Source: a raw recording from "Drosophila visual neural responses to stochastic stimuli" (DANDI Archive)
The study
The authors alter ion channel expression in single cell types of the fly motion-detection circuit and ask how the timing of excitatory and inhibitory inputs relates to the speed tuning of the direction-selective cells T4 (light edges) and T5 (dark edges). T4 is excited by Mi1 and Tm3 and inhibited by Mi4 and CT1.

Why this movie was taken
It is one of many recordings of T4 and T5 responses in manipulated and control flies. Going by its label (T4T5_GC6f_Mi1), this female is a genetic control: Mi1 driver, no manipulation. The optic lobe of the living fly is imaged by two-photon microscopy (930 nm); T4 and T5 express GCaMP6f, brighter when calcium rises. Left: fluorescence, fixed contrast. Right: dF/F against each pixel's 25th percentile in the clip, black -42.7% to white +410.4%, dim pixels damped. The clip covers the first 59.69 s of a longer session; each frame averages 4 raw frames, about 0.31 s apart at the stated 13 Hz (the header's 3 Hz is taken as an error). Visual stimuli were used, but their content and timing here are not stored. Scale and orientation unknown. Motion correction can leave black margins and jumps; stripes or uniform flicker are probably stray stimulus light.

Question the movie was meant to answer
In this control fly, does T4/T5 calcium change during the session, and if so where and when?

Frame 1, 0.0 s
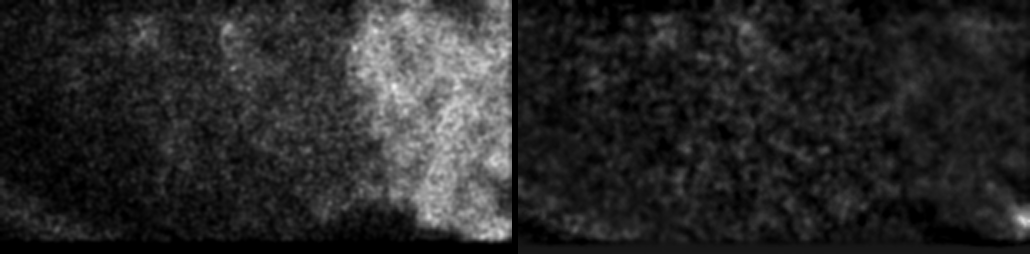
T4 and T5 are the fly's first direction-selective neurons, and at this moment their calcium sits mostly near rest. T4 dendrites in the medulla gather excitation from Mi1 and Tm3 and inhibition from Mi4 and CT1, while T5 dendrites in the lobula handle dark edges. Each cell sends an axon to one of four lobula plate layers, sorted by preferred direction. From other work, motion that way makes excitation and inhibition reinforce one another in time, so the cell depolarises, voltage-gated calcium channels open and GCaMP6f brightens. The study asks how the timing of these inputs sets the preferred speed; this fly, with unmanipulated Mi1, supplies the normal reference.

Baseline GCaMP6f differs greatly across the tissue: one mass is bright and mottled, the neighbouring region dim with a few faint patches. That contrast probably reflects indicator amount and packing of processes or cell bodies more than activity, since the bright mass is nearly dark in dF/F. I cannot assign either region to a layer with confidence. The only strong dF/F spot lies at the bright mass's edge, where a small tissue shift could mimic calcium entry. The close-up, within the dim region, shows only weak, noise-like speckle and no coordinated response.

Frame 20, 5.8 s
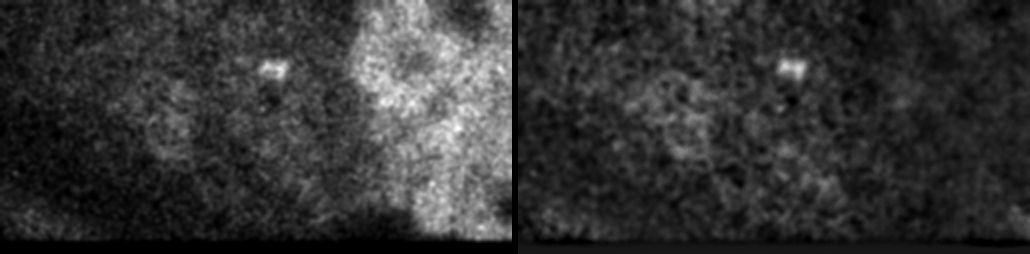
Small groups of T4/T5 processes in the dim region probably take up calcium briefly, one of them repeatedly, while most of the tissue stays near rest. A site on the side nearer the bright mass brightens as a thin process at 1.8 s, again as one of two patches at 4.9 s, and most strongly as a compact spot at 5.8 s, with a weaker diffuse patch farther from the mass. An oblique strand elsewhere lights at 4.0 s. The earlier signals each fade within about a second, in keeping with the fast decay of GCaMP6f known from other neurons.

Scattered activation would fit T4/T5 cells that each sample a small piece of visual space, and the returns to one site suggest that the same few cells are driven again, but without stimulus timing I cannot separate visual from spontaneous activity. A structure slipping briefly into focus could also produce the compact spot. The bright mass shows only a faint local rise around 4.0–4.9 s. The earlier edge spot has become a border streak and then faded, supporting tissue shift rather than calcium entry.

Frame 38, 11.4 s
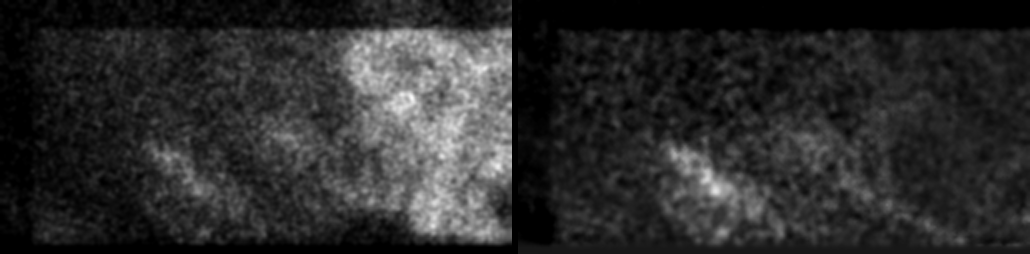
Calcium in the dim region rises in two separate bouts, the second of which starts to travel. At 8.3–9.8 s a row of patches in T4/T5 processes beside the bright mass lights almost together with weaker ones farther away, peaks at about 9 s, and ends last near the mass's lower border; little is left by 10.5 s. A strip of labelled tissue at the far lower corner brightens with it. Such overlap suggests shared drive reaching many neighbouring cells, but no stimulus record is available to test this.

At 11.1 s two new groups light close to the mass's lower border, side by side on two roughly parallel paths. By 11.4 s the one farther from the mass has become an elongated oblique band lying farther out, and the nearer one has moved a shorter step the same way. Co-active processes running along lobula plate layers could produce this. The wide margins at 11.4 s come from realignment of a jump, and the mass stays in place once realigned, so a new plane of focus is a weak explanation. A thin streak along the mass's lower border is probably movement. The mass itself shows little dF/F change.

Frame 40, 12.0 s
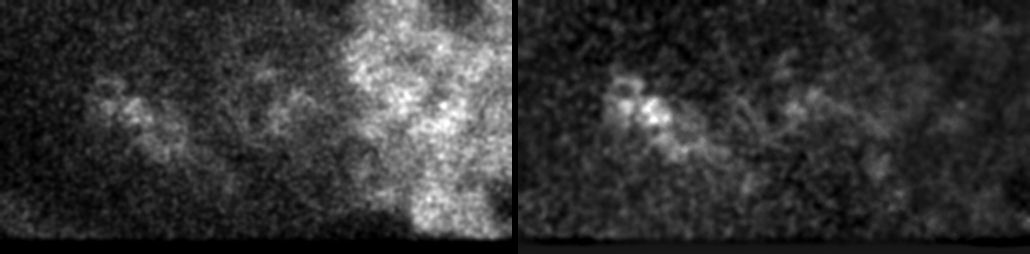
Calcium in T4/T5 processes rises further and passes along two paths together, away from the bright mass's lower border. On the farther path the band is strongest at 11.7 s, and its peak shifts along the path over about 0.6 s while the segment first active fades. On the nearer path a group between band and mass, farther out than its position at 11.4 s, brightens clearly at 11.7 s and has largely faded by 12.0 s, while the band's leading part stays bright.

In the lobula plate, T4/T5 terminals are laid out retinotopically (PMC8769539), so neighbouring terminals represent neighbouring points in visual space, and a moving edge could produce this sequence on two layers at once. Without the stimulus record, that is a guess. The band outlasts the return of the tissue at 12.0 s, when the border streak disappears, and its peak moves more than ten times as far as the mass does, so tissue displacement cannot account for the passage. The bright mass changes little in dF/F.

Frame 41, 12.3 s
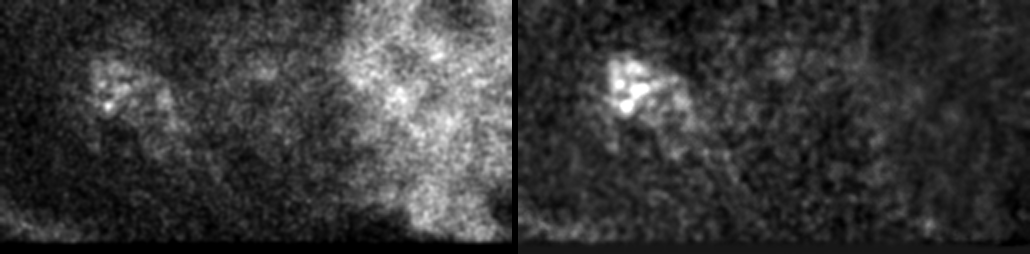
Calcium now concentrates in the T4/T5 processes farther along the outer path, while the groups active earlier return toward rest. Several compact spots there, separated by darker gaps, exceed any group's brightness at 12.0 s, and raw fluorescence rises with them. The neighbouring cluster that led at 12.0 s is reduced to weak patches. The group between band and mass has nearly faded, leaving only weak signal a little farther along its own path. The peak thus moves another short step away from the bright mass's lower border, as before.

The spots may be individual axon terminals or small clusters of them, each driven as its own point in visual space is stimulated. That would fit a passing edge, though this remains a guess. The cluster's loss within 0.3 s is quick even for GCaMP6f, but the step is about ten times larger than the shift of the mass between these frames, so activity has moved from cell to cell and the tissue has not simply been displaced. The mass shows no comparable dF/F rise, which argues against a global light artefact.

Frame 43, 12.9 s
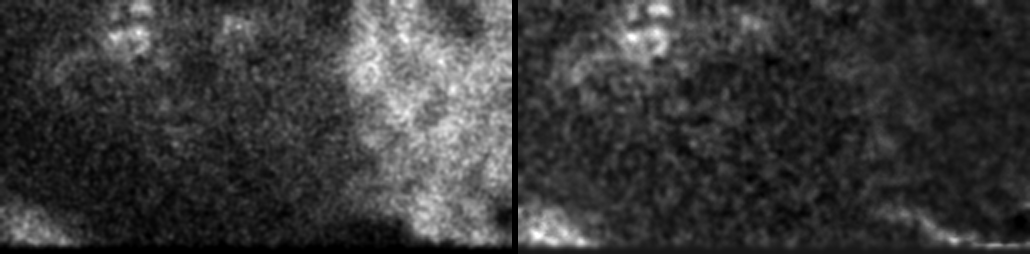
The outward passage continues: calcium falls in the T4/T5 processes that peaked at 12.3 s and rises in the next groups, toward the upper margin of the dim region, on both paths. By 12.6 s the compact spots have broken into weak, diffuse signal, while a cluster farther along the outer path and a smaller patch at the same height on the nearer path rise in both raw fluorescence and dF/F. At 12.9 s the cluster shows rounded spots, another lights beyond it at the field edge, and the smaller patch fades.

The paths bend toward the upper margin here, so the new cluster is no farther from the mass although it lies farther along its path. Staggered activation fits terminals with neighbouring receptive fields, probably reached in turn by a stimulus. The mass barely moves, so a shift cannot explain the handover.

The strip of tissue at the lower corner brightens to more than twice its early level. It is already bright at 12.6 s, before the mass's border streak returns, so calcium entry in another group of T4/T5 processes, perhaps T4 dendrites in the medulla, explains it better than tissue movement.

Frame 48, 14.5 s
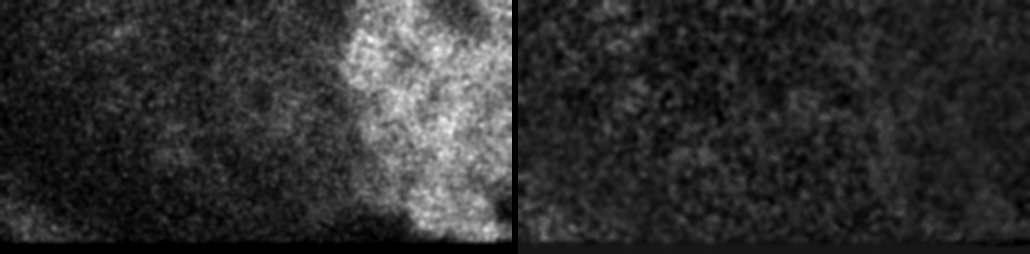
The outward passage leaves the field and the T4/T5 processes of the dim region return toward rest, ending an episode of about 2.4 s. The cluster at the upper margin is cut off by the field edge at 13.2 s and loses most of its brightness by 13.5 s, in raw fluorescence as well as dF/F. Only faint spots remain at 13.8–14.2 s, and almost nothing stands out at 14.5 s. The tissue moves slightly the other way, away from the upper margin, so the exit is the activity's own advance.

No neighbouring group takes over this time, which suggests that excitatory drive has stopped or moved to cells outside this field. Calcium channels would then close and pumps clear the remaining calcium, while GCaMP6f unbinding adds its own lag; delayed inhibition from Mi4 and CT1 could help end the response in T4, but this cannot be tested here.

The corner strip fades from 12.9 s while the mass's border streak stays strong until 13.5 s, again separating the two: the streak follows movement, the corner probably calcium.

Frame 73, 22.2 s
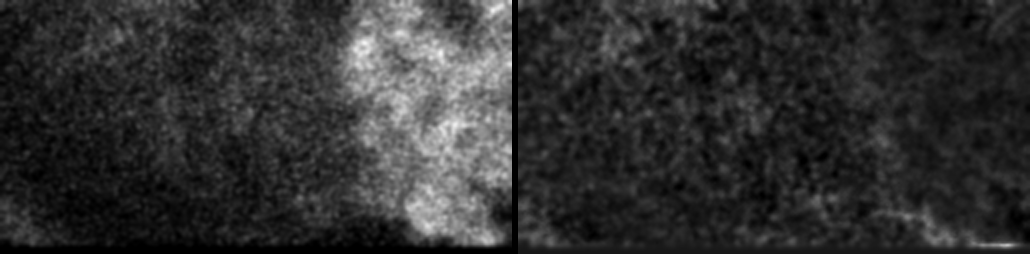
T4/T5 calcium in the dim region stays close to rest for almost eight seconds, with no return of the earlier passage. A faint, diffuse patch far from the bright mass, near the upper margin, stands out at about 17.8–18.5 s but barely exceeds the noise. The one clear exception is a small spot near the mass's lower border that brightens at 21.2 s, in raw fluorescence too, and is lost by 22.2 s. It could be calcium in a few processes, but the tissue shifts and the border streak returns at the same time, so refocusing is possible.

These cells are known from other work to respond weakly without motion in their preferred direction, so the quiet probably means that no effective stimulus reached them. Stray light outside the labelled tissue stays about a fifth to a quarter above its level before 8 s, so the screen is probably brighter but still. The border streak at 16.9 s and 22.2 s is not accompanied by a band or cluster, so small shifts alone do not reproduce the 11–13 s activity. The mass's mottling flickers without a sustained dF/F rise.

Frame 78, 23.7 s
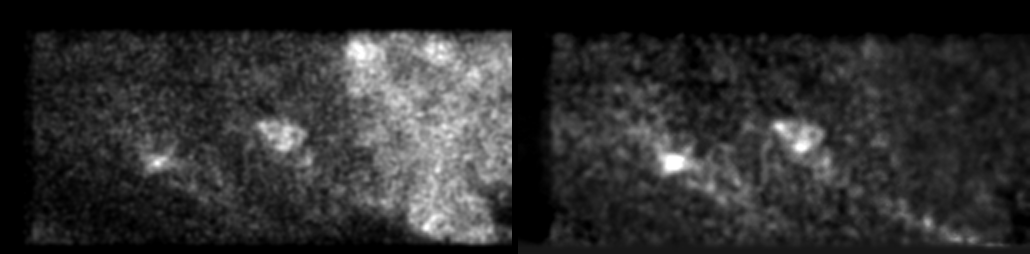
T4/T5 calcium rises again in the dim region, and the activity travels along two roughly parallel paths away from the bright mass's lower border. A faint patch and a small spot appear near that border at 23.1 s. By 23.4 s brighter spots lie farther along each path, and by 23.7 s two compact clusters, farther still, are strong in raw fluorescence and dF/F, while the segments they passed have dimmed.

The direction and paths repeat those of 11.1–13.2 s, about 12 s later, so a stimulus moving the same way and reaching neighbouring cells in turn is probable, though unconfirmed. It need not have the same contrast: a light edge would act through T4 and a dark edge through T5, whose terminals share lobula plate layers. Two paths could be two sets of those layers. Thin strands near the clusters may be connecting neurites.

The frame at 23.7 s had to be realigned after a jump and the border streak returns, but a rounded landmark in the mass barely moves while the activity advances far, so displacement does not explain it.

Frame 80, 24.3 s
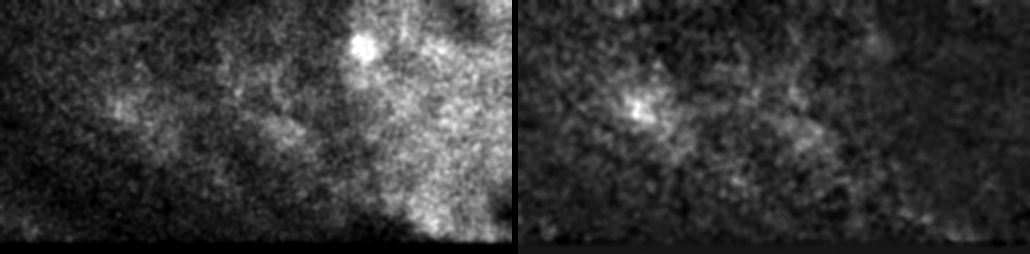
T4/T5 calcium moves one more step along the path farther from the bright mass, while the group on the nearer path returns toward rest. By 24.0 s the single compact spot has given way to several smaller ones with dark gaps between them, reaching from its old site away from the mass's lower border. By 24.3 s the old site is faint and the peak lies at the leading end, weaker and more diffuse. The nearer cluster dims almost in place, with only faint patches beyond it.

The separate spots may be terminals of neighbouring cells, probably excited in turn by a moving stimulus while calcium is cleared from those it has passed. The paths no longer keep step, so they may carry different cell types or layers, or the nearer cells may be slipping out of focus.

The tissue is back from its jump by 24.0 s and the rounded landmark at the mass's edge hardly moves, yet activity persists and advances, favouring calcium entry over displacement. The landmark itself brightens by about a fifth, most at 24.3 s; this could be a modest calcium rise in cells of the mass or a slight change of focus.

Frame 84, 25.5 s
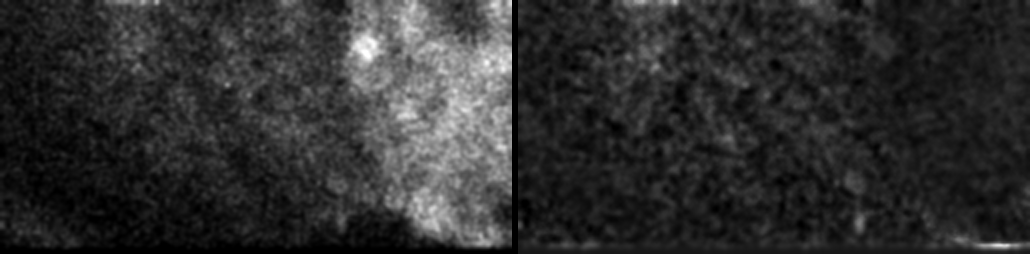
The farther path's T4/T5 activity finishes its passage: calcium rises in successive groups up to the upper margin of the field, then falls back near rest. By 24.6 s several bright spots lie beyond the 24.3 s site; by 24.9 s the peak is closer to the margin, and at 25.2 s only a fading group remains there. At 25.5 s little more than a weak remnant stands out, so the episode lasts about 2.5 s, similar to the first. The rounded landmark barely moves, making tissue displacement an unlikely cause. A stimulus leaving this field's share of visual space would explain the sequence, though this remains a guess.

The nearer group keeps its calcium until 24.6 s, with weaker signal reaching back toward the mass's lower border, and fades by 25.2 s. It therefore outlasts the decline I described at 24.3 s, perhaps through slower clearance or different inputs. The border streak is strongest at 25.5 s as activity ends, again separating it from the calcium response.

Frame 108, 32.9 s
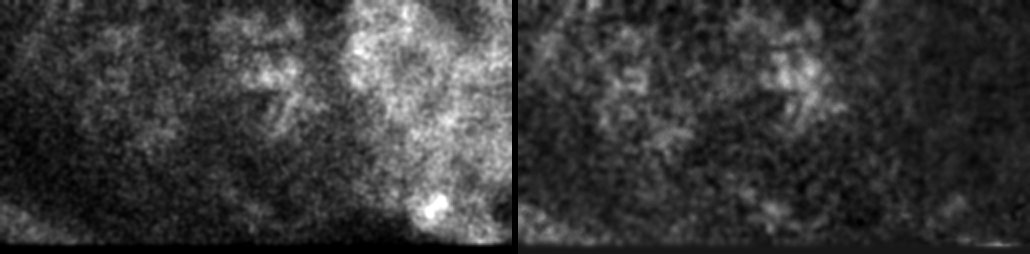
T4/T5 calcium rises again after a quiet second or so around 26.8 s, this time in groups that stay in place rather than along a path. A cluster on the nearer path, close to the upper margin, lights from 27.7 s and peaks at 28.3 s, sinks without reaching rest around 29 s, and peaks again just as strongly at 30.5 s as compact spots, probably axon terminals. As it fades, a second group at the same height on the farther path lights at 30.8–31.4 s. Both are weak by 31.7 s. Renewed drive to the same cells would explain the two peaks, and the handover would fit a small feature drifting across both layers; both are guesses.

By 32.6–32.9 s the activity is broader: a group nearer the mass and patches farther away brighten together in raw fluorescence and dF/F, and the lower corner strip rises with them, so shared input to many cells is probable. Stray light is about a third lower at 26–31 s than at 14–21 s; the screen has probably darkened, which would make the last passage a dark edge carried by T5.

A compact spot at the mass's lower tip brightens from about 30 s and stays bright, a refocused structure or modest calcium entry.

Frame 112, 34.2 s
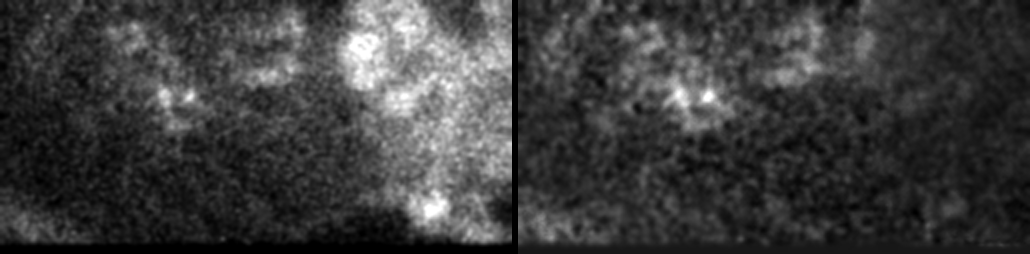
T4/T5 calcium moves between cell groups again, but on the farther path it now travels inward from the upper margin, opposite to the passages at 11–13 s and 23–25 s. After diffuse patches fade, spots appear near that margin at 33.5 s, brighten deeper along the path by 33.8 s, and give way to two compact spots, probably terminals, deeper still at 34.2 s. The active strip also lies nearer the bright mass than in the outward passages, so a neighbouring layer tuned to the opposite direction has probably been recruited; this remains a guess without the stimulus record.

The nearer group behaves differently at first. Its calcium concentrates in one cluster at 33.2–33.5 s, spreads toward the upper margin by 33.8 s, then weakens. It was already active in the broad rise before the passage, so this early activity may be a separate response rather than part of one simple edge sweep.

The compact spot at the mass's tip stays nearly in place, arguing against displacement. A rounded spot on the mass's edge facing the dim region brightens by about 40% in raw fluorescence, peaking at 33.8–34.2 s as processes at the same height are active. Calcium entry is likely, though refocusing could add to it.

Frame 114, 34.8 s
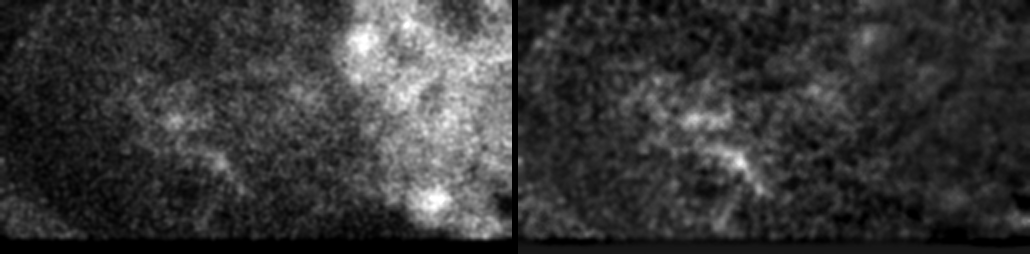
T4/T5 calcium continues inward along the farther path, away from the upper margin, as successive groups rise and fall. By 34.5 s the two compact spots give way to a broad, patchy band just deeper, with weak signal beyond its leading end. By 34.8 s that leading site is strongest, drawn out as a thin oblique process pointing toward the mass's lower tip; the band behind keeps one fading patch, while cells near the upper margin are close to rest.

The thin form suggests calcium in a neurite or a row of terminals seen edge-on, and a fainter strand nearby may be another. A stimulus moving opposite to the earlier passages remains the likeliest drive, though unconfirmed.

The nearer group weakens, and its remnant also lies deeper, so the opposite shifts I described at 34.2 s do not persist. The tip spot shifts slightly toward the upper margin by 34.8 s, against the activity's direction, so displacement cannot explain this advance.

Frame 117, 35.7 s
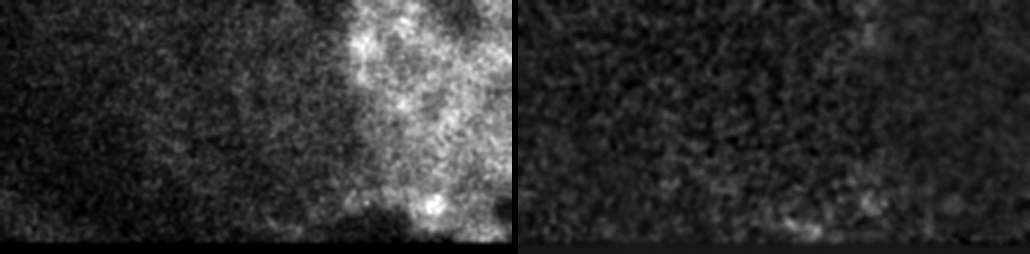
The inward passage finishes: T4/T5 calcium moves along the farther path to the field's lower edge beside the bright mass's tip, and the processes it has passed return to rest. By 35.1 s the thin oblique process has become a broader, weaker band reaching closer to the mass's lower border. By 35.4 s only diffuse signal remains at its leading end, and by 35.7 s little stands out except small spots at the lower edge. The nearer group is also back near rest.

The tip spot moves much less than the activity, so displacement cannot explain the advance. The passage takes about two seconds, much like the outward ones, as expected if a stimulus crossed the same visual region in reverse, though this is still a guess. The peak shifting within the oblique band favours a row of processes over the single neurite I suggested.

The last spots brighten in raw fluorescence too, but tissue slipping at the border could contribute.

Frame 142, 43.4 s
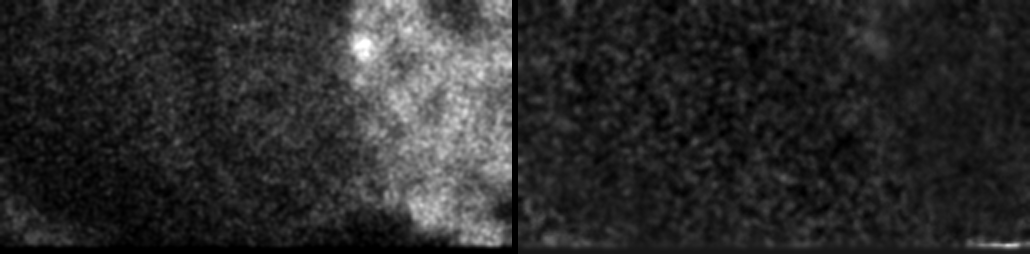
T4/T5 calcium in the dim region stays near rest for about seven seconds after the inward passage, with no group or path clearly lighting up again. The small spots beside the bright mass's tip are gone by 36.9 s, a pinpoint near the upper margin at 39.4 s appears in one view only, and faint diffuse patches on the farther path at about 38.5–41.5 s barely exceed the noise. This second long quiet period resembles that of 14.5–22.2 s, and stray light outside the tissue is back at the same raised level, so a still, brighter screen is probable.

The mass's tip spot weakens by 36.9 s and is lost in the mottling by 43.4 s, while a spot on the edge facing the dim region stays bright and becomes more compact from 40.9 s with a small dF/F rise. The whole mass also dims by about 5% at 42 s and stays dimmer. Opposite changes without a coordinated response favour focus drift, although a modest calcium decline at the tip remains possible. The far lower corner brightens moderately and unevenly from about 37 s, partly before the border streak strengthens, so tissue movement may explain only part of it.

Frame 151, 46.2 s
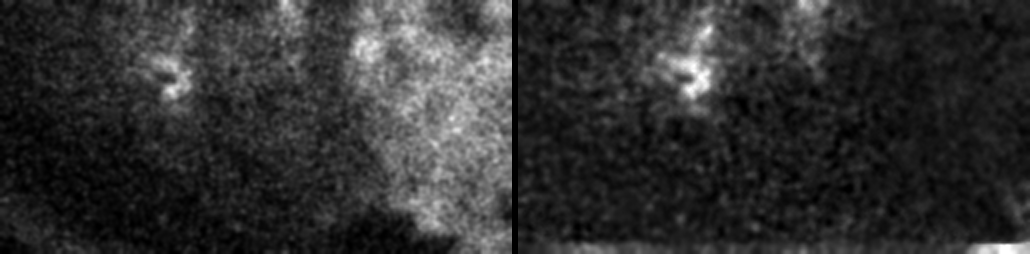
T4/T5 calcium rises again, ending about ten seconds of quiet since the last inward passage, and it again travels inward from the upper margin. The dim region stays near rest until 45.2 s. A patch appears at the upper margin at 45.5 s, a cluster of rounded spots just inside it at 45.8 s, and by 46.2 s a strong cluster lies deeper along the farther path, in raw fluorescence as well as dF/F, with a strand reaching back toward that margin. A second, weaker group nearer the bright mass lights at the margin from 45.8 s and follows inward.

The order and the strip used, nearer the mass than in the outward passages, match the 33.5 s passage, so a stimulus moving the same way is probably driving the same layer again. The cluster's hooked shape around a dark gap may be active terminals surrounding a silent or unlabelled process. The nearer group could be another layer sharing the drive.

The tissue shifts slightly from 45.5 s and the border streak widens, but the mass's edge spot moves little, so displacement alone cannot create the cluster. That spot blurs, so slight refocusing may contribute.

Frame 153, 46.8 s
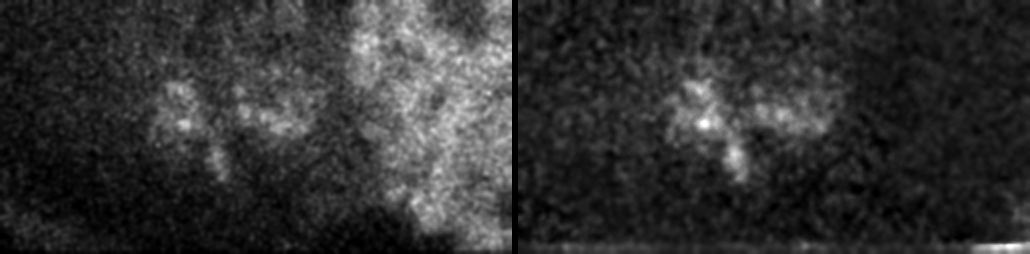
T4/T5 calcium advances inward along both paths together, so the same moving drive is probably reaching two sets of cells. On the farther path, activity spreads deeper and peaks at 46.5 s, just beyond the hooked cluster. By 46.8 s it has broken into weaker spots, the brightest deeper still, and a new elongated patch lights ahead, toward the bright mass's tip. The nearer group leaves the upper margin as scattered spots, then becomes a broad row at similar depth, brighter in raw fluorescence too.

The paths now keep step, unlike at 33–34 s, as expected if two layers or cell types view the same stimulus, though that is a guess. No broad rise of the nearer group preceded this passage, which may be why its own advance is easier to see. The dark gap stays roughly in place at 46.5 s while calcium falls around it, favouring a silent or unlabelled structure. The mass's edge spot barely moves, so displacement cannot explain the advance.

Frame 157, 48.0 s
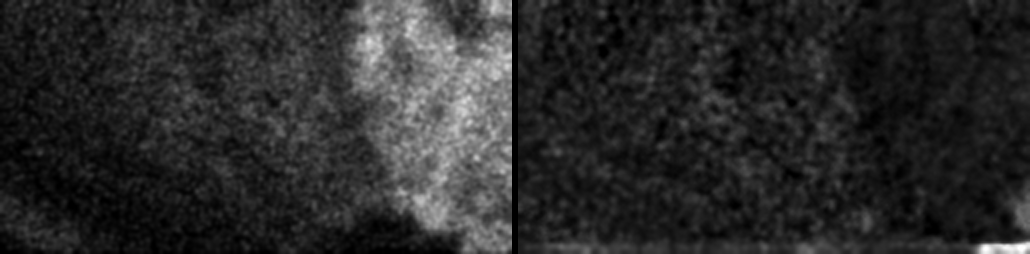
T4/T5 calcium completes its inward passage, and both paths return to rest. At 47.1 s the patch ahead of the farther cluster sharpens into a thin, curved process with a second spot beyond it toward the bright mass's tip, while the cluster behind has dimmed. By 47.4 s only a weak oblique band remains, reaching deeper, and at 47.7 s a small spot beside the tip outlasts it. Little stands out at 48.0 s.

The passage lasts about two seconds, starts about 12 s after the previous inward one, follows the same strip and ends beside the same tip, so a stimulus moving the same way was probably repeated. It need not be identical: stray light outside the tissue appears to fall during this passage, whereas it rose around 33 s, which would suit a dark edge acting through T5 now and a light edge acting through T4 then. This is a guess. The curved form could be a row of terminals or one neurite.

The nearer group shrinks to a compact bar with a spot ahead at 47.1 s, then fades almost in place, so the paths keep step only partway. The curved process dims sharply within 0.3 s; calcium clearance and GCaMP6f unbinding could explain this, but slight defocus may contribute.

